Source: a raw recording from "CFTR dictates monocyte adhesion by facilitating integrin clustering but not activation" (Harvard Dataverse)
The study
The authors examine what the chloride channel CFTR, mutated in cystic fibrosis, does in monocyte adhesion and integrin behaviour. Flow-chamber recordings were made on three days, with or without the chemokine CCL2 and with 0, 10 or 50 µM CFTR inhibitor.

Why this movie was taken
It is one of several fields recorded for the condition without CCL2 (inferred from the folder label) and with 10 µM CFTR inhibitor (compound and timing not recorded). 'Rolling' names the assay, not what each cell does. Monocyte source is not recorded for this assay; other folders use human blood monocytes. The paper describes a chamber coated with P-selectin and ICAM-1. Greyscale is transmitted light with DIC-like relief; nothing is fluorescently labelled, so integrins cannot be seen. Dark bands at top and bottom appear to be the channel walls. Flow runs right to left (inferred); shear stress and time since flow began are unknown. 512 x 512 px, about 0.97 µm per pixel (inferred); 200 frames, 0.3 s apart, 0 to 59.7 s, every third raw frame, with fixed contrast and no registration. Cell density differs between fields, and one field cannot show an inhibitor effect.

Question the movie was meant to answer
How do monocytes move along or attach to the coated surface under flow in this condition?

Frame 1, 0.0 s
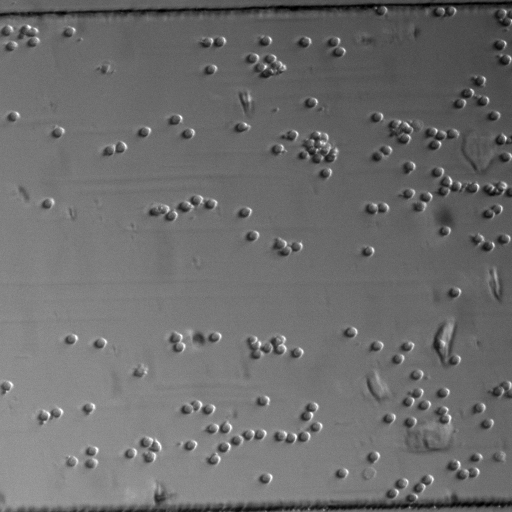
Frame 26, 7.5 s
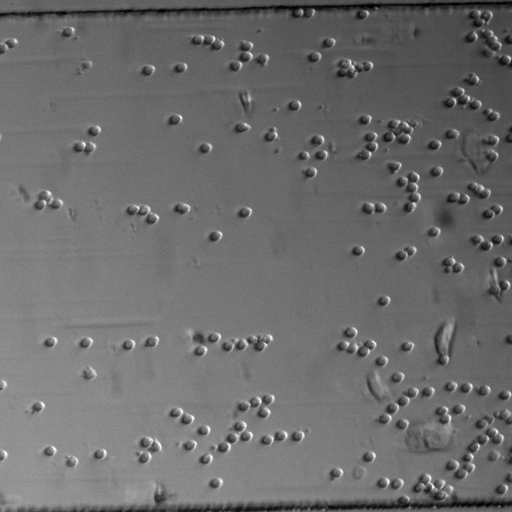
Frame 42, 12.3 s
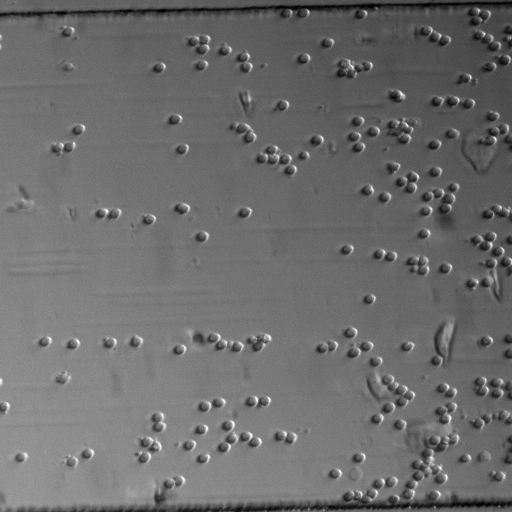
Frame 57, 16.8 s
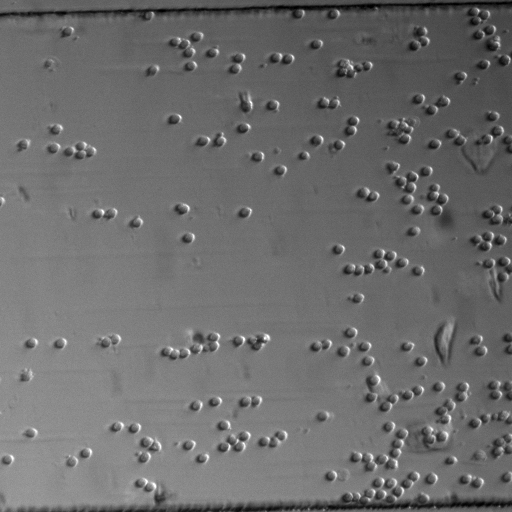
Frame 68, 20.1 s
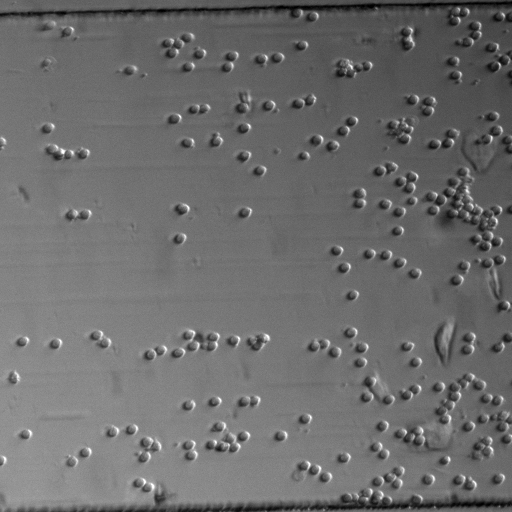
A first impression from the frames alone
A single monocyte rolls for about 15 s, then arrests and stays arrested to the end without CCL2. Seen, read by eye from the sheets: the cell creeps downstream about 28 µm from 0 to 15.3 s (near 2 µm/s, with a quicker stretch at 10-15 s). It then drifts only about 3 µm by 20 s and stays within about 1-2 µm to 59.7 s, with no neighbour clearly touching it as it stops and no spreading. The notes list fixed and rolling cells as coexisting classes; this cell changes class on camera. Established: selectin engagement can prime β2 integrins in leukocytes. Inference: the stop could mark integrin engagement on ICAM-1 during rolling, even with inhibitor present. A local dense or sticky patch of coating is the main alternative.

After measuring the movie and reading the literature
One slowly moving monocyte stops without added chemokine
One monocyte creeping along a coated channel slowed and stopped at about 17-20 seconds and stayed put to the end of the one-minute movie, but other cells had touched it as it slowed, long stops like this sometimes reverse in another field, and the movie cannot show which molecule holds the cell.

Mechanism first: whether integrins hold this cell cannot be tested here. Nothing is labelled or blocked, and no ICAM-1-free surface was available. What can be tested is whether one monocyte went from moving to stopped on camera.

It did. The cell moved about 28 µm downstream in 15 s, slowed, and was immobile from about 20 s to the end, with 0.14 px of jitter. Two trackers agree on its identity. Keeping every third raw frame could hide brief contacts but could not create 40 s of immobility.

Several details weaken the first reading. Motion was uneven: the cell had nearly paused by 7-10.5 s and then made a fast 13 µm run that began when a doublet touched it. A blurred passing cell lay against it at 14.7 s, beside the fitted break at 15.0 s, and a cluster touched it at 18.0-18.6 s. The claim of no contact is therefore wrong, and a part played by collision stays open. It was already slow (0.7 µm/s) at 15.3-18.0 s, when nothing touched it. Two later contacts shifted it by less than 0.2 µm. Contacts in general did not speed up moving cells: 46 of 344 against 201 of 1390 isolated cells. I did not test whether contacts stop cells.

I cannot show that it rolled rather than slid. Its surface pattern changed more while it moved (0.57 against 0.95), but half a pixel of misalignment gives 0.68 and some moving windows stayed at 0.90-0.93.

Such stops are rare but not unique: 4 of 751 eligible tracks passed inspection, 3 in this field and 1 in another 10 µM field. This cell had the longest pause of 126 movers in its field, but across six movies 36 of 920 movers paused more than 12 s, and one in the no-inhibitor field matched it. In that field, stopped cells later moved off; all four inspected releases were real. 'Stays arrested' therefore means until the movie ended. No inhibitor effect can be drawn.

Integrin adhesion is still the likeliest mechanism, at about even odds: in neutrophils, immobilised P-selectin activates β2 integrins without chemokine and ICAM-1 enhances this (PMC9692129). Neutrophils also adhere firmly to P-selectin alone (PMC5291781), and a sticky patch is not excluded because no other cell crossed the exact spot.

The source paper could not be opened; its abstract concerns adhesion and integrin clustering. This is a clear illustration of familiar behaviour, with little left as new beyond the cell type and drug.

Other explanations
1. Sticky coating patch or selectin-only hold (about 28%). FOR: not separable without controls; selectin alone can hold neutrophils. AGAINST: no other cell was seen to stop there; two cells 16-18 px below took 9-13 s to cross 16 px. No other cell crossed the exact spot, so the key test could not be run.
2. Tail of ordinary, reversible pauses (about 15%). FOR: 36 of 920 movers paused more than 12 s; 4 of 4 inspected releases in 0 µM field 4 were real; this cell had nearly paused before. AGAINST: longest pause in its field and no shift on two contacts.
3. Collision set or helped the stop (about 7%). FOR: contacts at 14.7 s, beside the fitted break, and 18.0 s. AGAINST: speed was already low between them without contact (0.7 µm/s at 15.3-18.0 s). A control for speeding up found 46 of 344 contacted movers gained more than 2 µm/s against 201 of 1390 isolated movers (p = 0.67); it did not test whether contacts cause stops.
4. Identity swap, drift or repeated frames: excluded in practice.
5. CFTR inhibitor effect: not testable from these fields.

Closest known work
Nearest opened: PMC9692129 (passages). Human neutrophils on immobilised P-selectin with or without ICAM-1: β2 integrin extends without chemokine, faster with ICAM-1. It cites ICAM-1 supporting arrest on P-selectin, especially with IL-8, and rolling-to-arrest within 30 s on P-selectin/ICAM-1/IL-8. Same: surface and time scale. Differs: neutrophils, labelled integrins, tethering and firm adhesion rather than rolling. Left as new: only that one monocyte with 10 µM CFTR inhibitor does this without added CCL2.
PMC5291781 (passages): firm adhesion of neutrophils to P-selectin alone without chemokine, at 0.2 Pa. Differs: neutrophils, no ICAM-1. It weakens the inference that a stop means ICAM-1 binding.
PMC9025114 (review passages): selectin signals give LFA-1 slow rolling; chemokine and other inflammatory signals give arrest. Differs: neutrophils.
PMC13685610 (passages): same group, chemokine-induced monocyte adhesion; differs: actin cortex, CytoD.
PMC3849276 (not opened, abstract excerpt): PSGL-1 ligation raises β2-dependent HL-60 adhesion to ICAM-1.

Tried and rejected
- Identity swap and stage drift: rejected.
- Rotation shown by texture: withdrawn. Small misalignment gives a similar drop, and some moving windows stayed at 0.90-0.93.
- 'No contact while slowing', my own earlier reading: withdrawn after viewing every frame from 37 to 61 apart from gaps already shown; contact at 14.7 s.
- Collisions dislodge movers but not fixed cells: not supported. Window counts were higher after contact in 4 of 6 movies and lower in 2. With one event per track the result was 13.4% against 14.5%, p = 0.67. Fixed cells: 0 of 105 contact windows sped up by more than 2 µm/s. The surge after the doublet may be coincidence.
- Conversion rate against dose: abandoned; few events, broken tracks, unequal density, and 2 of 3 hits in other movies look false.
- Sticky patch: neighbouring lane only; not excluded.

